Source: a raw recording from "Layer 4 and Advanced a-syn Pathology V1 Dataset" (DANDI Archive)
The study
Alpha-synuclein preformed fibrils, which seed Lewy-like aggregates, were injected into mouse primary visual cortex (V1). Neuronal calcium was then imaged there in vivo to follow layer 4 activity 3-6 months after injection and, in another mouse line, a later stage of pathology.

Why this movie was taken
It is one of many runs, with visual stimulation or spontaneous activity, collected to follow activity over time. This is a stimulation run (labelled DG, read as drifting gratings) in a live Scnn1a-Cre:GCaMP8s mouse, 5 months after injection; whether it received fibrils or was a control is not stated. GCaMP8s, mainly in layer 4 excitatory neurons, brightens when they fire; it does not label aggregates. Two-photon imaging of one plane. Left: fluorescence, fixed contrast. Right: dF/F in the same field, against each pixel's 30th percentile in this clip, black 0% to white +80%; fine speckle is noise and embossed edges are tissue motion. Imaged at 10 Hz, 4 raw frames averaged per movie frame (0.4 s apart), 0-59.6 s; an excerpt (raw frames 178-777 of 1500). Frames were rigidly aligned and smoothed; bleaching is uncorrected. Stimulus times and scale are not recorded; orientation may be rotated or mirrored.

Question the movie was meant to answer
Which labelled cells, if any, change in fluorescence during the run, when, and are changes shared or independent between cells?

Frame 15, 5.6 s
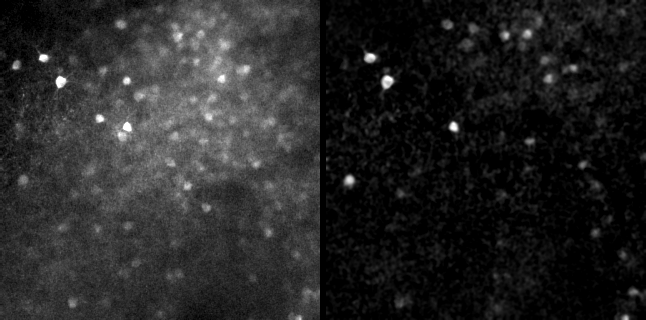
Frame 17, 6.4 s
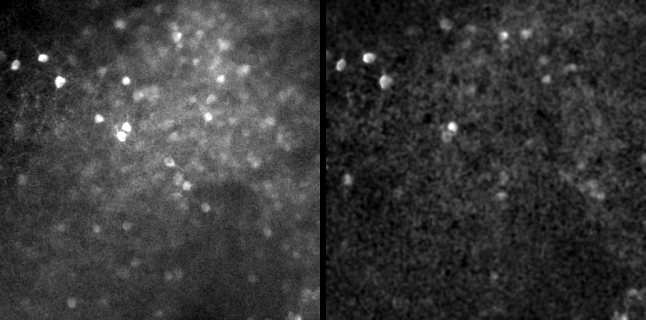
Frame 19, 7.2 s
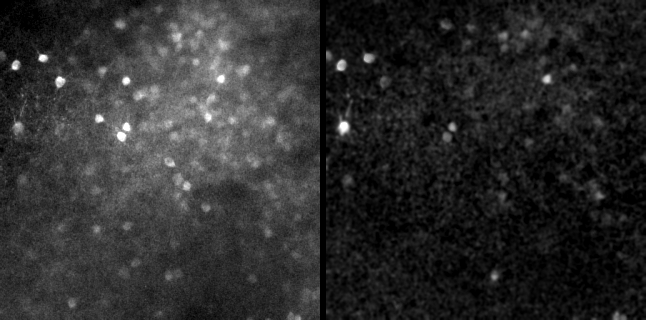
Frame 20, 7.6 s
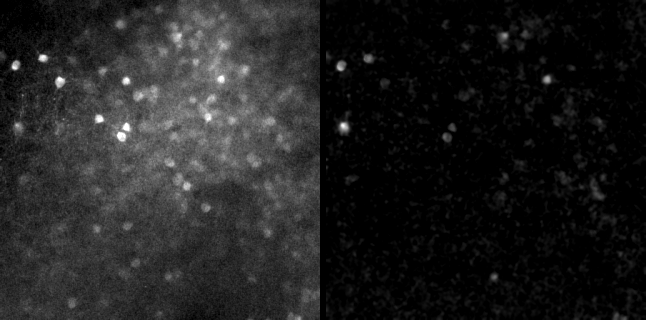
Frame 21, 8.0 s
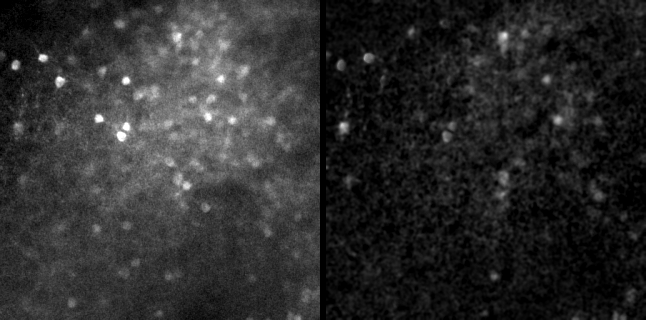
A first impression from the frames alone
A similar set of scattered layer 4 cells is raised at 5.6 s and again at 40.8 s. The notes treat the 5.2-5.6 s shared onset as a single event. At 40.8 s, elevated somata reappear at many of the same positions: three upper-edge cells, upper-left cells, the same member of the touching pair and a small centre-right soma. The lower-left cell of 5.6 s is not comparably raised, so the match is partial. A recurring, spatially scattered set fits one grating direction shown twice to similarly tuned cells, or a spontaneous ensemble being reinstated. The main alternative is a return to the same focal plane, since both episodes lie close to tissue movement (4.8 and 42.4 s).

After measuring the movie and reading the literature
Four cells brighten together three times, probably to gratings
In a one-minute recording, 4 of 113 visual cortex cells brightened together three times, and repeats of activity in all four stimulation movies, but neither spontaneous-activity movie, tended to fall on a 4-second rhythm, so the cells were probably answering the same visual pattern shown again.

The test that would settle this cannot be run: stimulus times and directions are not stored, so the cause is inferred.

What is seen is small but real. Of 113 segmented cells, 4 rise at 5.2 s, about 20.4 s and 40.4 s. With stricter thresholds this falls to 3 or 2. Between the two events the reader named, 5 cells are shared, of 10 and 13 risers, with r=0.57 against a 99% surrogate limit of 0.47. The reader missed the 20 s event, the closest match (r=0.68). The three form a triple whose weakest pair is 0.45, against 0.26 at most in permuted data; the separate dF/F panel agrees. Against this, comparing activity levels rather than rises gives only r=0.18, or 0.32 after detrending (clip-wide p=0.77 and 0.056). Most of the upper-left cells, the third upper-edge cell and the clipped touching-pair cell do not repeat cleanly.

Grating-driven repetition is the best account. Recurrence follows a 4 s rhythm in 4 of 4 stimulation movies (3 mice) and 0 of 2 spontaneous movies (2 mice). It remains when 8 event cells are removed. Matching pairs of events fall on it in 20 of 30 cases in this movie, with 30% expected by chance, and at chance in the spontaneous movies. Two measurements speak against a clean story. The first event is 2-3 frames off the rhythm relative to the later two, perhaps because a blurred frame hides its onset. And 3 of the 4 cells rise again at frame 119, off the rhythm, at a blurred frame. In one spontaneous movie, coarse signals (whole-frame mean, sharpness; 19 of 145 single cells) also show some 10-frame structure.

Could processing have made it? Averaging 4 raw frames cannot create a 10-frame rhythm confined to some runs, and sharpness and frame difference do not carry it here. A single plane can lose or gain cells with axial motion; the 20 s recurrence is sharp and precedes the nearest blur, and background texture is ordinary, but without a stack this is not excluded. The excerpt covers 60 of 150 s, so number of repeats and direction order are unknown. Clipping affects bright cells in the left panel, not the four core cells to any extent (at most 4% of frames).

The nearest opened paper, PMC7092962, already shows strong repeated grating responses at this depth. No biology is left as new, and nothing here bears on alpha-synuclein, since the mouse's treatment is unknown.

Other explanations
(1) Spontaneous ensemble reinstatement, about 9%. For: small shared core, off-rhythm partial recurrence at 119, first event 2-3 frames off. Against: the 4 s rhythm is in 4 of 4 stimulation and 0 of 2 spontaneous movies by the cell comb. (2) Focal-plane return or motion, about 6%. For: frames 13, 107 and 119-120 are blurred; the match at 119 coincides with one; several bright cells are clipped; no reference stack, so axial position cannot be measured. Against: the closest recurrence (52-56) precedes the blur at 57-58 and is sharp; background texture similarity to the first event is 0.94 and 0.92, within the clip's sampled 0.87-0.96 away from the event; after the blur at 107 core cells fall (a check map); neither sharpness nor frame difference carries the 4 s rhythm in the main movie (p=0.53, 0.97). Sharpness does carry it in two other stimulation movies (p=0.02, 0.005), where firing cells can themselves raise it, and in one spontaneous movie (p=0.02). (3) Shared arousal, about 4%: few cells rise and others rise in a control slot; no behaviour record. (4) Chance, about 1%: exceeds event-locked nulls, though the grid phase was chosen after seeing the events.

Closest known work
Nearest opened: PMC7092962 (passages), two-photon grating responses by depth in mouse V1: about 90% of cells at layer 4 depth respond, preferred response near 29% dF/F, conditions repeated at least 8 times. Same: grating responses in layer 4-depth V1 cells, similar amplitude. Differs: known stimulus log, 6.5 s gratings and 13 s blanks, no fibrils. Left as new: nothing biological; only that a 4 s rhythm can be recovered from files without stimulus times. PMC8643497 (opened, passages): fibril-injected mice, layer 2/3 somatosensory hyperactivity and synchrony; differs in area, layer, injection site and stimulus. PMC8376248 (abstract only): ensembles recurring over weeks in layer 2/3 visual cortex; differs in layer and time scale.

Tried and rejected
Mean-level similarity: weak, clip-wide p=0.77 raw and 0.056 detrended. Independent circular shifts as a null for the comb: invalid, since each cell keeps its own rhythm (the main movie gives p=0.99 against them); replaced by a common time-warp. Onset-count periodogram: no 10-frame peak in the main movie. Onset phase against raw frame number: peaks differ between runs (raw frames 16 to 31 of 40); not used. Single-cell rhythm beyond its own 95% warp limit: 40/113, 69/139, 21/121, 69/148 in stimulation movies, but also 19/145 in one spontaneous movie (4/142 in the other), where about 5% is expected. Whole-frame mean also carries the rhythm in the main movie (p=0.02), one other stimulation movie (p=0.01) and that same spontaneous movie (p=0.02), so this coarse measure does not separate the two kinds of run.

